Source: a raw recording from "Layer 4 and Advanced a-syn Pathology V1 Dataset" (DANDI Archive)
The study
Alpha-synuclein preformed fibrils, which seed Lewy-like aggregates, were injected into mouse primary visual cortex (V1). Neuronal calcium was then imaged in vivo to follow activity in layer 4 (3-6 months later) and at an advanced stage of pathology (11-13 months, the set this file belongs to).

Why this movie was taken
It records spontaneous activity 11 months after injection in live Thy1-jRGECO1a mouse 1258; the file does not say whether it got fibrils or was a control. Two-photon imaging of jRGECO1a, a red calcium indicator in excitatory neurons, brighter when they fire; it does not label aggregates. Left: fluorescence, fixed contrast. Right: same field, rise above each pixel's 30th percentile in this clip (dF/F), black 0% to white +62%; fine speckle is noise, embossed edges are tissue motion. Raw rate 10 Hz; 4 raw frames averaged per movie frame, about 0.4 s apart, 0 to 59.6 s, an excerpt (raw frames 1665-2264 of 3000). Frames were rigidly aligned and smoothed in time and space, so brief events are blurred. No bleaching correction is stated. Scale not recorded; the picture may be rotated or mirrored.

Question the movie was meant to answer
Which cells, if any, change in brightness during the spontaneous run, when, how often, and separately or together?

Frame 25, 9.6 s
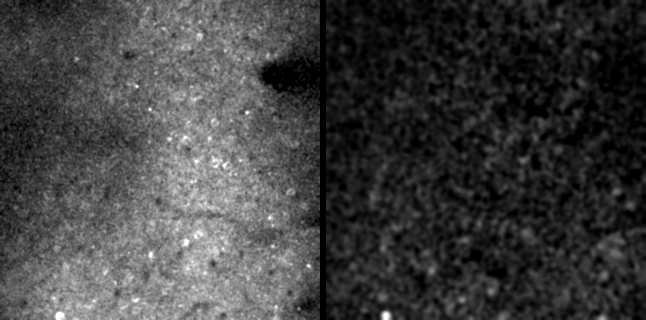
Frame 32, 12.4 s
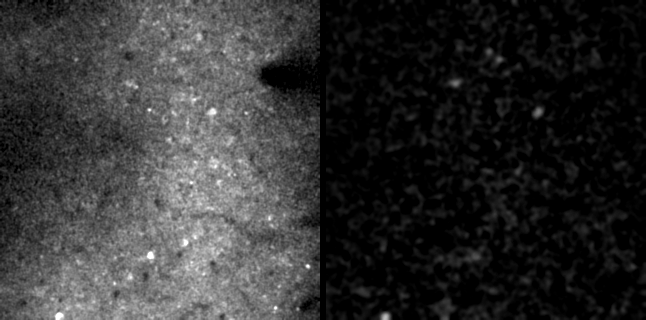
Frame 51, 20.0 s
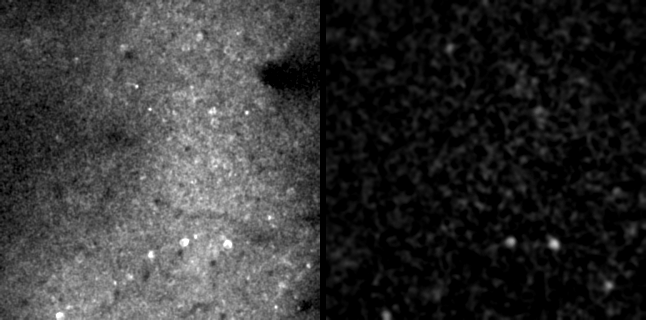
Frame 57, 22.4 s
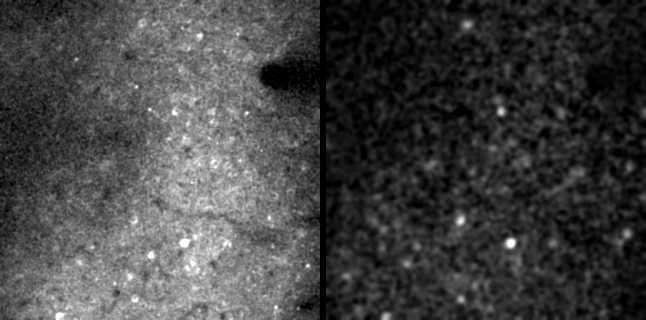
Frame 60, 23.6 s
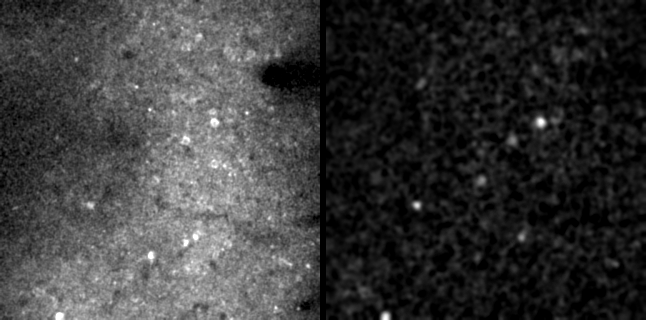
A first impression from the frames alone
A persistently bright soma appears to drop below its own surroundings during broad neuropil rises. Seen: this body stands out in the fluorescence panel in most sampled frames, yet in dF/F a soma-sized dark spot sits at about its position at 9.6 s and again at 54.0-54.4 s, while the surrounding neuropil is raised. It is bright again in fluorescence by 55.2 s. It is modestly raised at 1.6, 4.8, 31.2 and 34.0 s, so it is not inert. Inference: a tonically active or calcium-loaded neuron that is inhibited during some population events, a cell of opposite sign to its neighbours. A lateral or focal shift of a bright body could also make a dark hole, and it was raised in the 5 s episode, so the sign is not constant.

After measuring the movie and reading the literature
Bright neuron pauses, but not against its neighbours
One usually bright neuron really does dim below its own typical level around 9.6 s and 54 s, but both times it began dimming before the surrounding tissue brightened and was net recovering as the tissue rose, so there is no good sign that its neighbours' activity switches it off.

What cannot be tested comes first: there are no spikes, no focus record and no treatment label, so cause, including inhibition and any link to synuclein, is open. The claim kept concerns one body and two episodes.

A bright body at (151,255) leaves dark soma-sized holes in dF/F near 9.6 s and 54 s. The dimming is real: 6-9% below its 30th-percentile level at f24-26 and 11-7% below at f135-136, against noise of about 1%, while its ring is 1-9% raised. In fluorescence it is brighter than its ring in 150 of 150 frames. It drops below its own usual level, not below its surroundings.

Processing helps to make the hole. The baseline is the 30th percentile of a 60 s excerpt; with a 5th-percentile baseline no hole frame remains. The dF/F panel is floored at zero, the fluorescence panel is clipped over about 30-70% of the soma in most frames, and averaging and smoothing blur timing by about one movie frame. They do not create the dimming itself. Residual motion is too small to do so. Focus is not excluded, especially for the field-wide dimming at 7 s, although most of 39 other bright bodies do not dip in parallel.

Inhibition by population events needs the dip to start with the neuropil rise. In 2 of 2 marked episodes it starts earlier, bottoms before the ring peak, and is net recovering from ring onset to peak. Across 10 ring events, some sharing an onset, soma is net higher at 9 and lower at 1. Holes are no commoner than chance: 5 frames against 10.3.

Several measurements weaken my reading. Soma sags again at f24-26 while neuropil stays up. It is clearly below its median at 3 of 9 field peaks, and the field is above its median at 4 of 8 soma troughs. The positive soma-ring correlation (0.58) falls to 0.14 or -0.02 after f46 with 0.7x or full ring subtraction, and one slope variant is negative (-0.29, p=0.03). I therefore do not claim that the cell follows the population; it is typical of 40 bright bodies (ranks 17 and 21), perhaps loosely coupled.

The inferred account is a frequently active neuron that pauses. The same appearance is found in 4 of 5 other movies, with timing untested there and this cell not traceable.

The record reports no such cell and no source paper was found. The nearest paper opened, on Thy1-jRGECO1a mice, covers the indicator, its lysosomal background and neuropil correction; nothing general is left as new.

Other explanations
1. Inhibition of this cell by population events (about 5%). For: largest relative dip of 40 bodies at f135-137 and second largest at f24-26; the f24-26 sag; soma lower across the f96 event; the -0.29 slope variant. Against: timing in 2 of 2 marked episodes, net rise at 9 of 10 ring events, overlap no more than chance. Inhibition itself is untestable here.
2. Lateral motion (about 2%). Against: shifts at most 0.45 px, predicted change at most 2.2%, dips survive a following disk.
3. Focal or illumination change (about 10%; more for the 7 s trough that leads into the 9.6 s hole). For: the whole field dims at about 7 s and bodies (199,36) and (212,112) also fall about 27-30%; similarity to the mean image is lower at f135-142, when many cells are active. Against: median relative change of the other 39 bodies is +2.8, +2.2, -0.6, -2.4% at f19-21, f41-43, f24-26, f135-137, against -14 to -16% here. No z data, so it cannot be excluded.
4. Inert bright deposit diluted by neuropil (about 3%). For: bright core persists. Against: core falls from clipped 431 to 300 and surround from about 341-352 to 233.

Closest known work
Nearest opened: PMC6181368 (passages read), Thy1-jRGECO1a mice in V1. Same indicator, promoter and area. It corrects neuropil at 0.7 and says jRGECO1a accumulates in lysosomes, adding background. The passages read do not describe pauses of a bright cell. Left as new: only one cell's pauses, with no new principle.
PMC8643497 (passages read): two-photon imaging in somatosensory cortex 9 months after striatal fibrils; more spontaneous activity, and correlations raised during whisking. Differs in area, indicator and injection site; low values are zeroed for correlations, so negative deviations are not examined.
PMC13171287 (abstract only, a check, not opened): macaque V1/V4 neurons range from weakly to strongly population-coupled. Different species and method.
PMC4451462 (abstract only, a check, not opened): L5B motor-cortex neurons suppressed in movement; opposite-sign cells exist, but this cell is not shown to be one.
PMC5823956 (abstract only, a check, not opened): neuropil contamination of soma traces.

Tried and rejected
Lateral displacement: registration, shifted-mean prediction and a following disk could not produce the dips; a first registration attempt failed on an unsupported argument and was redone. Inert body: rejected, core and surround vary. Opposite-sign coupling: most variants do not show it; one of nine slope variants does (f46-128, full subtraction, p=0.03). An earlier draft said the soma follows neuropil; narrowed, because subtraction removes most of that after f46. A count of dF/F holes anywhere was too permissive (tens per frame) and was not used. Following the cell into same-mouse movies was impossible. Not runnable: z focus, spikes, treatment.

